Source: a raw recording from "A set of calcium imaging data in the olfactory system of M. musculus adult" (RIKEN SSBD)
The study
Two-photon GCaMP imaging of sensory neuron cell bodies, their axon terminals in glomeruli, and mitral/tufted cells, comparing activity during nasal airflow (natural breathing, artificial sniffing or continuous flow) and during odors at several dilutions.

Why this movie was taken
It is one of a series of short scans of the dorsal bulb in a living, anesthetized adult mouse, showing ongoing activity of mitral/tufted cell dendrites in glomeruli with GCaMP3 (brighter when calcium rises). The series also includes faster narrow strips; this is a slow full field. No odor is listed; airflow condition and sniff times are unknown. Both panels show the same 509 x 509 µm field (1.99 µm per pixel). Left: fluorescence, gray. Right: dF/F against the whole-movie mean, blurred by 5 µm: black no change, red to yellow to white increases, blue to cyan decreases. There are only 3 frames, 0.429 s apart (0 to 0.9 s), so the baseline includes every frame shown and is not a rest level. No motion or bleaching correction; sniffs are not resolved and flicker or banding may be aliasing.

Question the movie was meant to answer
Without a listed odor, does fluorescence differ between frames, and if so where in the field and in which direction?

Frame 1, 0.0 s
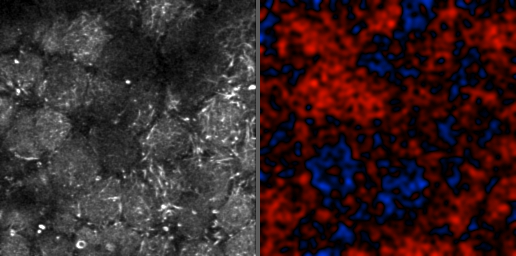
Mitral and tufted cells send apical dendrites into glomeruli, where they branch into dense tufts. Here these tufts appear as rounded, finely textured patches, mostly about 80 to 110 µm across, packed side by side. Each glomerulus normally collects axons from sensory neurons sharing one odorant receptor. Their glutamate excites the tufts, while periglomerular and short-axon cells restrain both partners. Because sensory neurons can also respond to airflow itself, breathing can drive glomeruli without odor; this scan asks whether such ongoing activity differs between them.

GCaMP3 already reveals uneven resting brightness, with some glomeruli bright and filamentous and others dim. Expression, focal depth and resting calcium could all contribute. A small ring with a dark centre is probably a soma whose nucleus excludes the sensor.

Calcium signal sits slightly above the three-frame mean across much of the field, most coherently in a group of neighbouring glomeruli in the upper left. It is below the mean in one rounded glomerulus nearer the centre of the field and in a patch beside it. That glomerulus-sized contrast hints at separately driven channels, but the speckle is probably noise, and broad elevation could reflect bleaching or motion. One frame cannot show whether any glomerulus is rising or falling.

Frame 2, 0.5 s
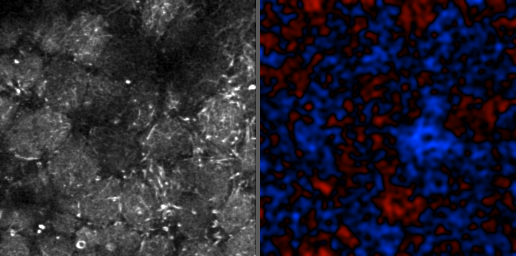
Mitral and tufted cell tufts lose calcium signal across most of the field, but not equally. GCaMP3 signal falls by only about 4% overall, yet by 6 to 14% in the upper-left glomeruli, which reach roughly the mean, and by about 11% in the upper right corner and along the bottom edge. One filamentous glomerulus just right of centre drops about 12%, to clearly below the mean, consistent with calcium being cleared from its tuft as excitation wanes. A few glomeruli go the other way: one at the top edge and one low in the centre rise 6 to 7%, from below to above the mean, and the rounded one that was low at the start recovers toward it.

Bleaching or a shared fall in drive could contribute to the broad loss, but neither alone would spare the bright neighbour of the right-of-centre tuft, which is scanned at nearly the same time and stays slightly above the mean. In other work on anesthetized mice, breathing at 2 to 4 Hz drives sensory terminals and mitral and tufted cells with different timing [PMC7378796], so sniff-driven input shaped by local inhibition is a plausible cause. Glomeruli far apart down the scan are sampled at different moments of a breath, so some opposite changes may be one rhythm caught at two phases. Tuft structure itself is essentially unchanged.

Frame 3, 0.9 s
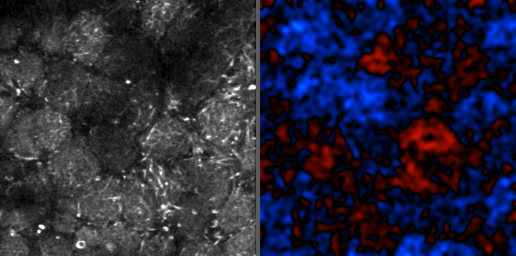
Mitral and tufted cell dendrites in the filamentous glomerulus right of centre regain calcium. GCaMP3 signal there climbs about 17%, from clearly below the mean to above it within one 0.43 s interval, and rises about 9% in the tissue just below. A fresh volley of sensory input, probably airflow-linked, or release from local inhibition could reload these tufts this fast. A dim upper-central glomerulus rises by a similar fraction after also starting low.

Other glomeruli move differently. The bright neighbour on the right falls slightly below the mean, the low-central one loses its elevation, and left-central glomeruli rise by 3 to 4%. The upper-left group continues down, now 5 to 14% below the mean, as do the upper right corner and bottom edge. Calcium clearing after earlier activity would fit; the whole field drops less than 1% in this interval, so uniform bleaching explains little of it.

So fluorescence does differ between frames without a listed odor, in glomerulus-sized patches and in both directions. The filaments of the rebounding tuft keep their sharpness and position, so a focus shift is an unlikely cause. Three samples still cannot establish a rhythm: breathing faster than the frame rate could appear as either a dip and rebound or a steady decline.

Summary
Sensory neurons release glutamate onto mitral and tufted cell tufts within glomeruli, while local interneurons restrain both. Sensory neurons can respond to airflow as well as odor, so each glomerulus may carry ongoing activity. Here GCaMP3 shows closely packed tufts whose structure stays stable for 0.9 s while their calcium signals diverge.

At 0.0 s an upper-left group of glomeruli, the upper right corner and the bottom edge are above the three-frame mean, while a rounded left-central glomerulus and a patch to its right are below it. By 0.5 s most of the field has dimmed, the upper-left group has fallen to about the mean, and the filamentous glomerulus right of centre dips by 12%; only a few, including top-edge and low-central glomeruli, rise. At 0.9 s the filamentous glomerulus rebounds by 17% to above the mean and the upper-left group is now below it. The left-central glomerulus, the patch and a dim upper-central glomerulus have risen, while the bright right-hand neighbour falls slightly. Airflow-driven input shaped by inhibition could produce these courses, but the movie does not show the cause.

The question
Yes for whether, where and in which direction; the cause stays open. Fluorescence differs between frames without a listed odor, in both directions and in glomerulus-sized patches well above pixel noise. The clearest cases are the filamentous glomerulus, below the mean at 0.5 s and above it at 0.9 s, and the upper-left group, which falls by 10 to 27% from 0.0 to 0.9 s while the whole field loses 5%. The left-central glomerulus and the patch rise by 7 to 10%. Bleaching alone cannot do this, and tufts shift by less than about 0.5 µm with no loss of sharpness in the filamentous glomerulus, so motion or focus is unlikely to explain its swing. However, each pixel's three values are measured against their own mean, so a rise in one frame forces lower values elsewhere. Rest level, rhythm and sniff linkage cannot be determined here. Two faster strips of the same series, also without a listed odor, carry a 2.9 Hz oscillation strong in one part of the strip and weak elsewhere, within the 2 to 4 Hz breathing range of anesthetized rodents [PMC7378796]. A similar rhythm sampled every 0.43 s would advance about a quarter cycle per frame and could yield changes like these.

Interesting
1. The upper-left group declines while the left-central glomerulus rises over all three frames. They may receive differently timed input or inhibit one another through short-axon cells, which inhibit output neurons of other glomeruli [PMC7304284]. If scan lines run down the field in order, the two are sampled 0.1 to 0.2 s apart, so one shared breathing rhythm caught at different phases is a simpler alternative. Confidence is low. Record faster with a respiration trace, then block the nostril or silence short-axon cells.

2. The filamentous glomerulus changes in a ring: a bright core about 10 µm across changes by 4% or less during dip and rebound, while the surrounding tuft swings by 12 to 15%. The core is as bright as the tuft or brighter, which argues against a vessel or non-expressing process; it may be a thicker dendrite or another process with steadier calcium. Confidence is low to moderate, since few pixels cover it. Image it at higher magnification through depth, and fill single mitral or tufted cells.

3. The dim upper-central glomerulus dips and rebounds by nearly the same fraction as the filamentous one despite weak resting fluorescence. Dim tufts may be as strongly driven as bright ones, with low expression or deeper position explaining the dimness. Confidence is low, because few photons make the ratio noisy. Compare raw changes across repeats, adding a calcium-independent marker to separate expression from resting calcium.

